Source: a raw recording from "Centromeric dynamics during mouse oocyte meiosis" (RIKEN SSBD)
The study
The collection holds confocal time-lapses of mouse oocytes on SUMO, PIAS SUMO ligases, Sgo2 and PP2A at centromeres, and on centromeric cohesion.

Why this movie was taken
It is one of several recordings of oocytes expressing mEGFP-PIAS1; a parallel set expresses a dominant-negative form, PIAS1(dn) C350S. Nobody chose this one for what it shows, so it may be uneventful. Left panel: fluorescence, with mEGFP-PIAS1 in green and H2B-mCherry (chromosomes) in magenta, a maximum projection of 10 planes 2.7 µm apart, so depth is lost. Right panel: transmitted light, middle plane only. Each panel is a 30 µm field at 0.094 µm per pixel. There are 105 frames about 9.46 min apart, from 0 to 983.4 min; time 0 is the start of the recording, and the stage then is not recorded. No treatment time is given. Six frames are missing and black. Images are smoothed, gamma 0.8, with one fixed contrast per channel for this movie, so a weak channel can show mostly background. Bleaching is uncorrected. Jumps of the whole field are probably the microscope re-centring.
Question the movie can be used to ask: where is the mEGFP-PIAS1 signal relative to the chromosomes, if it is detectable, and how do both change over the recording?

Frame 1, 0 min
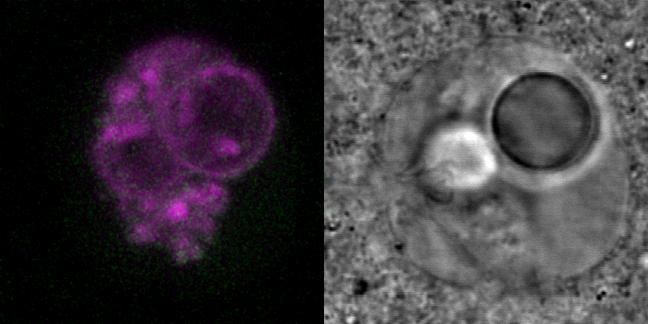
This is a mouse oocyte arrested in prophase of meiosis I, its germinal vesicle still intact. A smooth nuclear boundary about 22 µm across separates clear nucleoplasm from granular cytoplasm. Inside, a dense nucleolus nearly 10 µm wide sits beside a smaller rounded body, probably a second nucleolus out of focus. H2B-mCherry shows chromatin wrapped around both as rims, with threads between them and brighter clumps that are probably pericentromeric heterochromatin. Such perinucleolar chromatin is typical of fully grown, largely transcriptionally silent oocytes that are competent to mature. No condensed bivalents have formed.

In such oocytes, high cAMP keeps CDK1 inactive. Once that brake lifts, the envelope breaks down, bivalents condense and align on a spindle, and homologues separate as a polar body forms. Separase cleaves arm cohesin, while Sgo2–PP2A protects centromeric cohesin, holding sister chromatids together until meiosis II.

PIAS1 is a SUMO E3 ligase, and this recording asks where it sits relative to the chromosomes through these steps. mEGFP-PIAS1 is dim but clearly nuclear. It follows the chromatin, including the perinucleolar rims and threads, is weaker in chromatin-poor nucleoplasm and over the nucleoli, and is near the display floor in the cytoplasm. It brightens with H2B density, so PIAS1 is probably bound to chromatin as well as imported, though it forms no discrete foci.

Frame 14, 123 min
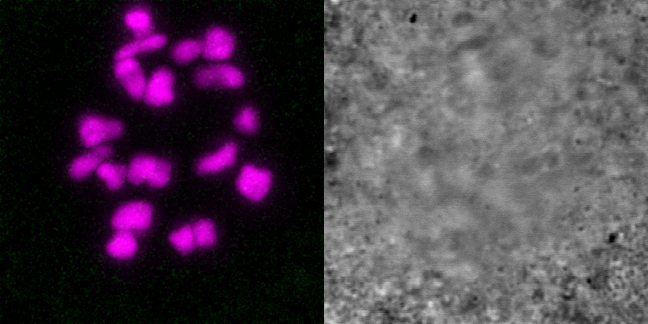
The oocyte has resumed meiosis I and reached prometaphase. CDK1 activation probably drives this, by phosphorylating lamins and nucleoporins and activating condensin. mEGFP-PIAS1 times the first step: still concentrated in the nucleus at 9 min, it is almost gone by 19 min, when the nuclear border is still visible. The envelope has therefore probably become leaky between 9 and 19 min, releasing PIAS1 from chromatin and diluting it into the much larger cytoplasm. By 19 min perinucleolar chromatin is resolving into coarser threads and the large nucleolus has shrunk; a sharp chromatin rim around the smaller body supports its being a second nucleolus. By 28 min both nucleoli are gone, the nuclear border is no longer distinct, and chromatin is collapsing into thick, crowded bodies.

After this fast phase, compact, often bilobed bivalents separate more slowly. By 104 min they are spread around a fairly clear centre, and at 123 min they remain scattered, not aligned. An unlabelled microtubule mass is probably pushing them outward, as in other mouse oocytes. Compaction concentrates H2B, largely explaining its brightening, though continuing expression may add to it.

After its release, mEGFP-PIAS1 is near the display floor, without detectable enrichment on bivalents or centromeres.

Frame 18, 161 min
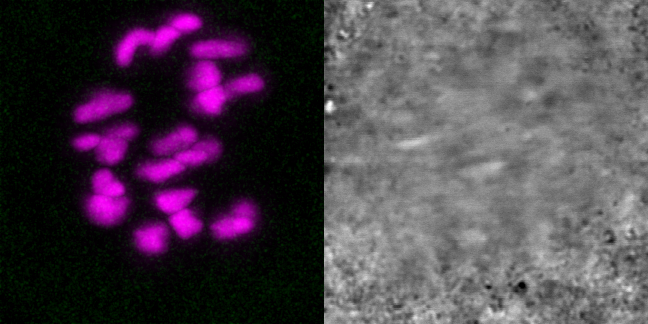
The oocyte is still in prometaphase, but its spindle is probably becoming bipolar. Bivalents keep changing neighbours from frame to frame while staying in a loose oval around a partly open interior. By 151–161 min several have become slender rods sharing a similar shallow tilt, whereas at 123 min orientations were more mixed. Fine streaks in transmitted light run the same way through a granule-poor area. The two brightest coincide with bivalents in the middle plane, while the fainter texture probably reflects aligned spindle microtubules.

Shared stretching suggests that homologous kinetochores are being pulled towards opposite poles, with chiasmata and arm cohesin resisting. Without kinetochore or tubulin labels, biorientation remains a guess. Other bivalents are still compact or differently oriented, and no single plate has formed. In mouse oocytes, early attachments are often lateral or incorrect and are corrected over hours, so this slow, uneven alignment is expected.

A diffuse mEGFP-PIAS1 signal is slowly building up across the field, probably as the injected message is translated, but the bivalents, even the stretched ones, do not clearly stand out from it.

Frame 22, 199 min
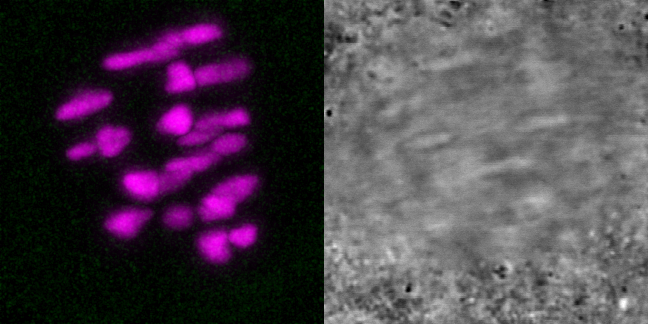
The spindle is now probably bipolar along most of its length, and tension is spreading to more bivalents, though congression is incomplete. The bivalents have changed from a loose oval into rows of rods with one shared shallow tilt. From 180 min, fine streaks run the same way across the granule-poor area, most clearly at 189 min and extending beyond the chromosomes. This strengthens the case for aligned microtubules, although the brightest streaks at 199 min again overlie bivalents.

Bivalents continue to shuffle between frames, and some have entered the formerly open interior. Several are gathering on one side, but a few remain toward the opposite pole, so the group is still about 18 µm long along the presumed spindle axis and no plate has formed. Slender rods are dimmer than compact bodies, as expected if pulling spreads the same chromatin over more length. The compact ones probably lack stable biorientation or are viewed end-on.

Diffuse mEGFP-PIAS1 keeps rising, but it still shows no clear enrichment on the bivalents.

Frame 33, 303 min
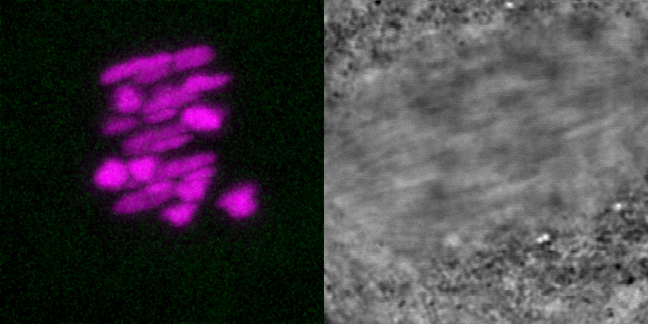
The bivalents are now congressing into a broad band across the spindle, nearly 5 h after the envelope became leaky, so the oocyte is in late prometaphase. Until 236 min they stayed widely dispersed. From 246 min they formed an oblique band, and between 284 and 303 min the rods still lying poleward came into it. Excluding one outlier, the group has shortened along the spindle axis from about 18 to 13 µm. Chromokinesins, CENP-E and kinetochore attachments probably drive this, as in other mouse oocytes.

Fine streaks now run parallel across a granule-poor area and extend beyond the band on both sides, which strengthens the case for a bipolar spindle. Many bivalents remain stretched along it, so chiasmata and arm cohesin are still resisting the pull, with no sign of homologue separation. Several bright compact bivalents have joined the band, so compaction alone does not prevent congression. One similar body remains outside, probably not yet stably bioriented.

Diffuse mEGFP-PIAS1 has roughly doubled since 199 min, consistent with continuing synthesis. The bivalents exceed it only marginally and evenly, with no centromeric foci.

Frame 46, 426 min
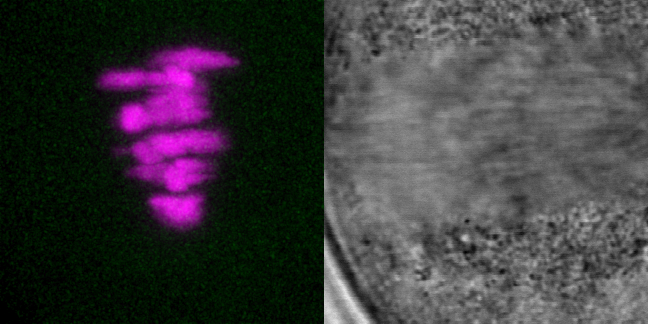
The bivalents are nearing metaphase I alignment, nearly 7 h after envelope breakdown, though not by one-way congression. The outlier was back near the band by 321 min, but compact bodies and short rods lay on both sides of it at 359 min, and others remained outside at 388 min. Crowding prevents tracking each one, but this suggests repeated loss and correction of attachments. Most form a tighter stack by 426 min, with two long rods still offset toward opposite poles. Homologues have not separated, so arm cohesin is probably still intact.

The rods and streaks first steepened, then turned together until nearly parallel to the field's horizontal edge. That co-rotation is good evidence that the streaks are spindle fibres. The oocyte's edge has also come closer to the chromosomes, most clearly after 388 min. This may be actin-driven spindle migration, which in mouse oocytes makes division asymmetric, although whole-cell rotation or a focal shift could contribute.

Diffuse mEGFP-PIAS1 keeps rising, and by 426 min the bivalents stand out weakly from it, by about 40% and without foci. H2B has stayed steady while this excess grew, so bleed-through is unlikely; PIAS1 is probably beginning to reassociate with the chromosomes.

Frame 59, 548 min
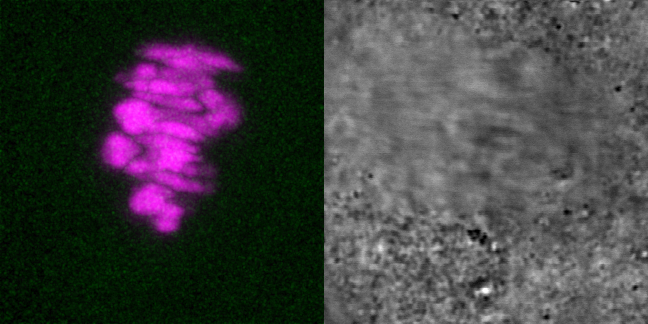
The oocyte remains in late prometaphase or an unstable metaphase I, almost 9 h after envelope breakdown, because its bivalents keep leaving and rejoining the plate. The stack loosens by 463 min, and at 492 min a compact bivalent lies apart toward one pole, with the group spanning about 16 µm along the spindle axis. By 511 min a compact body instead protrudes toward the opposite pole, and at 530–548 min the group is back to 12–13 µm, little tighter than at 426 min. Aurora kinases are probably still destabilising incorrect attachments, as known in mouse oocytes.

Many bivalents stay stretched along the spindle without separating, so separase has probably not been activated. Unstable attachments may be sustaining checkpoint inhibition of APC/C, but nothing here reports that directly.

The oocyte's edge recedes and is gone from the field by 511 min, so its earlier approach was not sustained migration in this view; rotation or focal shift may explain it.

mEGFP-PIAS1 is gradually accumulating along the bivalents. Its excess over the diffuse signal more than doubles, from about 40% to 70%, while H2B rises only slightly. The coating is broad, without discrete centromeric foci, and develops before homologues separate.

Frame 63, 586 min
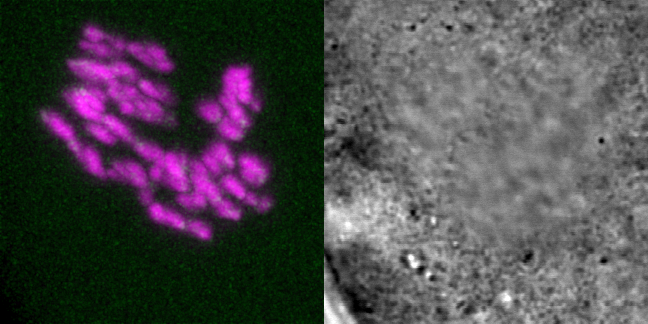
The oocyte has probably entered anaphase I, about 9.5 h after envelope breakdown. The change falls between 577 and 586 min, after hours of slow bivalent rearrangement. Until 577 min the homologues remain joined in stretched rods, with one compact bivalent protruding poleward. By 586 min the chromosomes form many smaller, dimmer bodies, often end to end along a newly oblique axis, and the set has lengthened along that axis from about 13 to 24 µm. APC/C probably released separase to cut arm cohesin, letting homologues move apart.

Spindle tilt could spread the chromosomes too, and two polar masses have not formed. But a turn alone would not explain the smaller bodies. A separate cluster lies to one side, perhaps derived from poorly aligned bivalents; mouse oocytes can start anaphase with such bivalents present.

mEGFP-PIAS1 changes from the broad, weak coating of late metaphase I, still present at 577 min, to its first focal enrichment, with patchy flecks on many bodies. H2B has dimmed, so bleed-through is unlikely to explain this. Falling CDK1 activity may permit recruitment, but the flecks cannot yet be assigned to centromeres.

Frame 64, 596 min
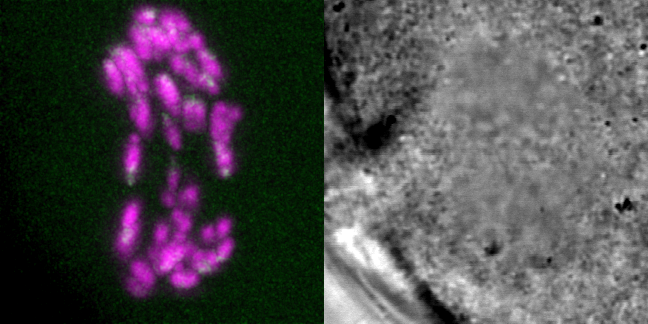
The oocyte is in anaphase I: its chromosomes now form two groups on opposite sides of a thinly populated midzone, confirming the earlier inference. In one frame interval the set has lengthened from about 24 to 27 µm and its axis has turned by roughly 45°. Kinetochore pulling and spindle elongation probably both contribute, now that separase has presumably cut arm cohesin. A dark cleft has appeared at the oocyte's surface beside the chromosomes, probably the first sign of the furrow that will pinch off the polar body.

Segregation is uneven. One group looks larger, and several rods lag between the two. A thin pair of tapering bodies points end to end across the gap, suggesting homologues that are late to disjoin or still joined by a strand. Overlap prevents counting, so missegregation is only possible.

mEGFP-PIAS1 enrichment is clearer, with foci in both groups and on laggards, so both chromosome sets can recruit it at this stage. It concentrates at the ends of several chromosomes and reaches slightly past H2B, which argues against bleed-through. Mouse chromosomes are telocentric, so poleward tips could be centromeres, but tips facing the midzone are also marked. These could be telomeric ends, or centromeres of laggards pulled the other way.

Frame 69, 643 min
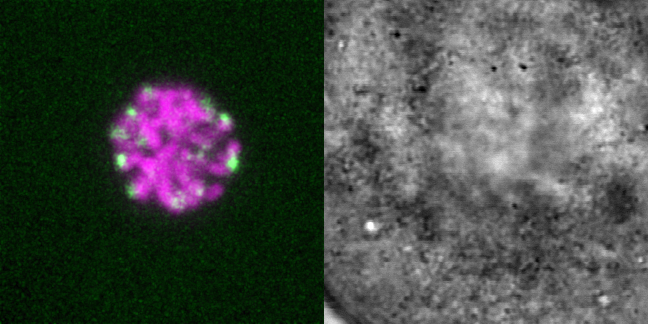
The oocyte has finished segregating its homologues and is in telophase I or the transition to meiosis II, with polar body extrusion probably under way. At 605 and 615 min a rounded dome, outlined by a dark border, lies at the oocyte's surface next to the retained chromosomes. At 605 min one set lies, dim, over the oocyte's edge beyond the dome, and by 615 min it has left the imaged volume, probably carried out in the forming polar body. The laggards trail the retained set at 605 min; one body still trails at 615 min, and by 634 min that set is a round cluster about 11 µm across. Most laggards probably rejoined it, so aneuploidy is possible.

mEGFP-PIAS1 sharpens from scattered flecks into discrete foci between 615 and 643 min, many at outward chromosome ends and some within the cluster. A faint H2B-poor streak also lies between the sets at 605 min. Local recruitment fits better than compaction, because the cluster does not shrink as the foci brighten. In mouse oocytes protected pericentromeric cohesin keeps sister chromatids together after meiosis I (PMC8629431), and pericentromeres are plausible sites for these foci. Without a kinetochore marker, distal ends remain possible.

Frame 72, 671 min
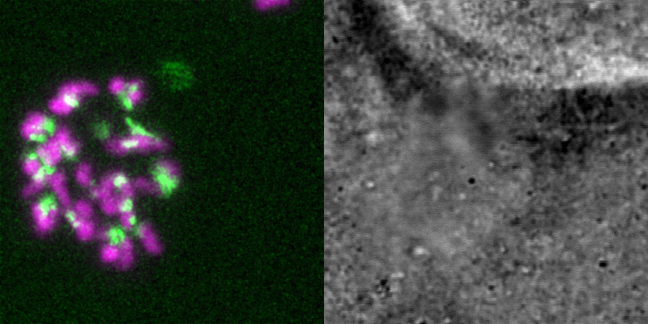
The oocyte is moving straight into meiosis II: its retained chromosomes disperse as separate dyads, with no sign of a rebuilt nucleus. The cluster loosens slightly by 652 min, hollows at 662 min, and by 671 min has spread from about 12 to nearly 18 µm along its longest dimension. CDK1 reactivation and assembly of a second spindle probably drive this, so prometaphase II is likely.

mEGFP-PIAS1 brightens further, and many foci now sit where two chromatin lobes meet or midway along rods. After arm cohesin is lost, telocentric sisters stay joined only near their centromeres, so this strengthens the pericentromeric reading and weakens the distal-end alternative. PIAS1 could be promoting SUMOylation there, but its activity is not shown. It also extends beyond H2B as a filament, a fan and faint diffuse patches; these could be H2B-poor chromatin or protein assemblies.

H2B reappearing across a cell border at 671 min supports polar body extrusion.

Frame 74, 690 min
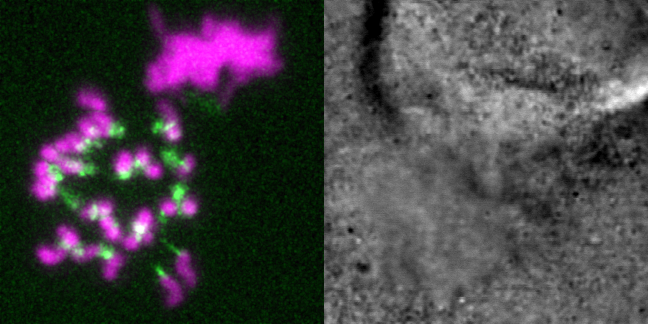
The oocyte is in prometaphase II, its dyads now arranged loosely around an open interior. They spread from about 18 to 22 µm along the longest dimension, and paired lobes are easier to resolve. A clearer, granule-poor zone surrounds them, where the second spindle is probably assembling. The sister cell and its single ragged chromatin mass come into the field at 681 min, confirming polar body extrusion; unlike the oocyte's set, that chromatin stays clumped.

mEGFP-PIAS1 reaches its brightest around 671–690 min, while the dyads are still unaligned, and marks the junctions of several V-shaped dyads, consistent with pericentromeric cohesion sites. The polar body's much brighter H2B carries no foci, only a faint even signal that could be bleed-through. This rules out bleed-through as the source of the dyad foci and suggests different recruitment or protein supply in the polar body.

The assemblies beyond H2B change shape between frames, and the faint patch near the cell border fades. At 690 min, two neighbouring rods each carry a PIAS1 thread pointing toward the group. These may be stretched pericentromeric material; whether the rods are separated sisters is unclear.

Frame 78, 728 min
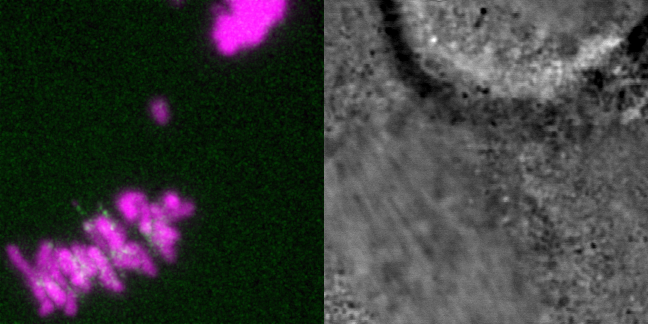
The oocyte is approaching metaphase II: its dyads gather by 700 min and form an oblique plate by 719 min, within about 30 min, whereas bivalents shuffled for hours in meiosis I. The rods lie parallel to fine streaks in a broad granule-poor area, so they are probably bioriented on a bipolar second spindle. They remain in one plate, so there is no sign of wholesale sister separation and enough centromeric cohesion probably persists.

mEGFP-PIAS1 on the dyads is already declining at 700 min and falls faster as they align, so that by 728 min about a third of the 690 min signal is left, as weaker flecks on the plate and thin wisps beyond it. The diffuse PIAS1 signal stays constant while this happens, so bleaching is unlikely, and H2B stays bright, so loss of focus is too. PIAS1 is probably being released as attachments form, perhaps through phosphorylation or deSUMOylation, which this movie does not report; stretching could dilute it further.

A small H2B body, without clear PIAS1 foci, lies beside the polar body chromatin at 719 min and near the cell border at 728 min. It may be a detached polar body chromosome, but the projection cannot show which cell holds it.

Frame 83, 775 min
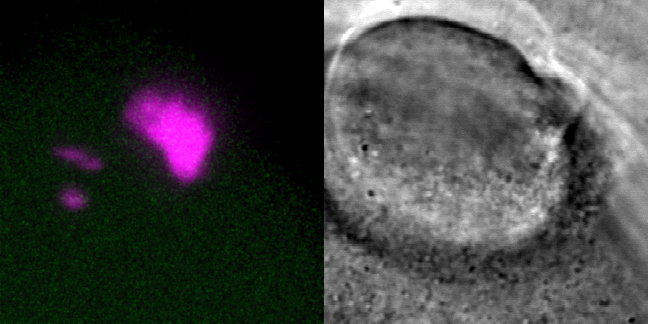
The oocyte has probably settled into metaphase II. At 738 min its dyads form a tighter, straighter plate with parallel spindle streaks alongside. mEGFP-PIAS1 persists there as weak flecks and short wisps at about the level of 728 min, so release looks incomplete rather than total. The plate then drifts out of the field and is gone by about 756 min, so its later state, including the expected CSF arrest, cannot be read.

The field now holds the polar body, about 22 µm across, with its chromatin in one clump and no PIAS1 foci. From 738 min a slender H2B rod about 5 µm long lies beside the clump, perhaps the spike that projected from it earlier, so at least two bodies are apart from it, fitting the uneven anaphase. The small body closes on the rod from about 11 to 4 µm, mostly after 756 min, and ends within the polar body's outline. It probably belongs to that cell, though depth is lost.

The diffuse PIAS1 signal fills both cells and stops at their edges, as expected for dispersed mEGFP-PIAS1, with some autofluorescence possible.

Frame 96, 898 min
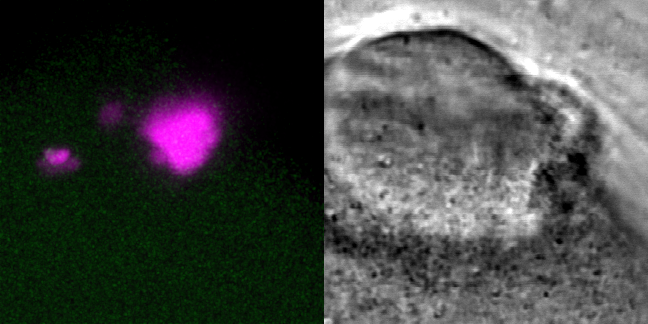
The first polar body is slowly reorganising its leftover chromatin, while the oocyte's own chromosomes stay out of view, so the metaphase II plate cannot be followed. The clump's dimmer lobe narrows and fades until 832 min, is barely connected at 860 min, and from 870 min is a faint separate body, about 7 µm from the clump's centre at 898 min, as the main mass becomes rounder. This could be a chromosome separating or early chromatin fragmentation; a shift in depth could also explain its dimming.

The slender rod and small body meet by 813 min, overlap, and have swapped sides by 860 min, which strengthens the case that both lie in the polar body.

The polar body's edge near the oocyte bulges from 785 min as a smooth, granule-poor crescent over a darker inner border, which shrinks as granular cytoplasm fills it and is nearly gone by 832 min. This resembles membrane blebbing from a weakened actin cortex. The edge is smooth at 860 min but lumpy again at 898 min.

mEGFP-PIAS1 gives weak but repeated flecks on the small pair, clearest at 832–851 and 889 min, often where the two bodies touch. The clump shows only a faint even signal without foci, which bleed-through could explain.

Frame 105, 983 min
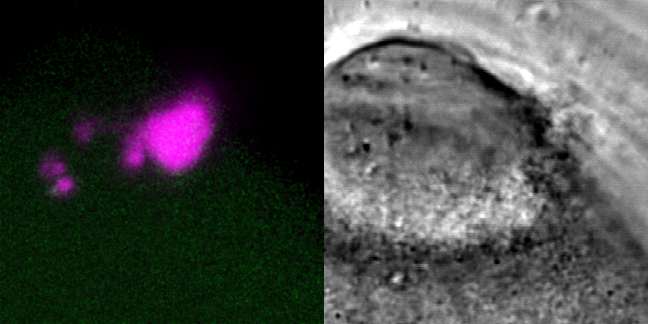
The first polar body's chromatin keeps fragmenting slowly, rather than rounding up as it seemed to at 898 min. The clump becomes oblique and grows a distinct lobe, clear from about 927 min. The faint detached body moves from about 7 to 8 µm from the clump's centre, and from about 936 min a thin H2B trail points back to the clump. That supports its having come from the clump, perhaps as a trailing chromosome or decondensing chromatin. The small pair also opens, to about 3 µm at 974 min, and closes again to under 2 µm by 983 min, so the two bodies are still moving rather than simply separating.

Weak mEGFP-PIAS1 flecks persist at the pair's junction or edge, so this small chromatin keeps some PIAS1. The much brighter clump again shows only a faint even signal, with no foci.

The lumpy shoulder between the cells smooths by 946 min. A shallow bulge appears and flattens by 964 min, and a pale rounded patch lies outside at the end, consistent with continued cortical blebbing. The oocyte's chromosomes never return to view, so metaphase II arrest remains untested here.

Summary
CDK1 activity, spindle forces and stepwise loss of cohesion drive this oocyte's divisions; only their results are visible. The oocyte starts with an intact germinal vesicle, which becomes leaky at 9–19 min, when nuclear mEGFP-PIAS1 disperses, and loses its nucleoli by 28 min. Compact bivalents first spread around an open centre, then stretch along a probably bipolar spindle and form a broad band by 303 min. Some keep leaving and rejoining it until 577 min, probably as incorrect attachments are corrected. Anaphase I begins by 586 min and is clear at 596 min, with rods lagging between the two groups; separase has presumably cut arm cohesin. A dome probably representing the forming polar body is visible at 605–615 min. The retained chromosomes form a cluster by 634 min, then disperse as dyads by 671 min without rebuilding a nucleus. The dyads align by about 719–738 min, much faster than the bivalents did, then leave view by about 756 min. Only the polar body is followed afterwards, and its chromatin slowly fragments.

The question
The movie answers this largely. mEGFP-PIAS1 moves through five states. It starts nuclear and follows chromatin at 0–9 min. It then disperses and stays off the bivalents while its diffuse level slowly rises, probably from new synthesis. From about 426 to 577 min it coats the bivalents weakly and evenly, reaching about 77% above the diffuse signal while H2B changes little. Flecks appear at 586 min, mark both separating sets by 596 min and sharpen into foci at 615–643 min. The foci are brightest at about 671–690 min, often where dyad lobes meet, then fall to about a third by 728 min as the dyads align, while the diffuse signal stays constant. This fits strong, transient pericentromeric recruitment between the divisions, on top of weaker chromatin binding before it. There is no kinetochore marker and depth is lost. The plate left view early, and in another mEGFP-PIAS1 recording the signal dipped on alignment and then recovered, so lasting release should not be assumed. PIAS1 activity and SUMOylation are not reported.

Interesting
1. Chromatin binding may need PIAS1's own activity. In two recordings of the dominant-negative C350S form, the protein filled the nucleus without marking chromatin and never stood out on condensed chromosomes, even through anaphase I in one. Three other wild-type recordings, like this one, showed both nuclear chromatin signal and later chromosomal signal. I am fairly confident of the difference, though expression and display contrast differ between movies. Matched expression with SUMO2/3 staining would test it.

2. PIAS1 extends beyond H2B as threads and patches at 662–700 min; two neighbouring rods each carry a thread at 690 min. A similar H2B-free patch near the retained set appears in two other wild-type recordings, so it is not unique to this cell. These could be stretched pericentromeric DNA or chromatin-free protein assemblies. The extensions are clear, their identity is not. DNA dye, CREST and SUMO2/3 staining with satellite FISH would test this.

3. The two chromosome sets diverge: both carry PIAS1 foci at 596 min, but by 690 min the oocyte's dyads are bright and the polar body clump has none, although small fragments beside it later carry weak flecks. Polar body chromatin may lose recruitment sites or run short of protein. I am fairly confident of the difference, not the cause. Following both sets continuously, with total mEGFP-PIAS1 and a CDK1 sensor, would help.

4. Anaphase I follows hours of unstable alignment and leaves laggards; small H2B bodies later lie apart from the polar body clump. Weak attachment or residual cohesion could cause this, and overexpression or imaging stress could contribute. The lagging is clear, aneuploidy only possible. Chromosome counts and kinetochore tracking, with uninjected and low-light controls, would test this.

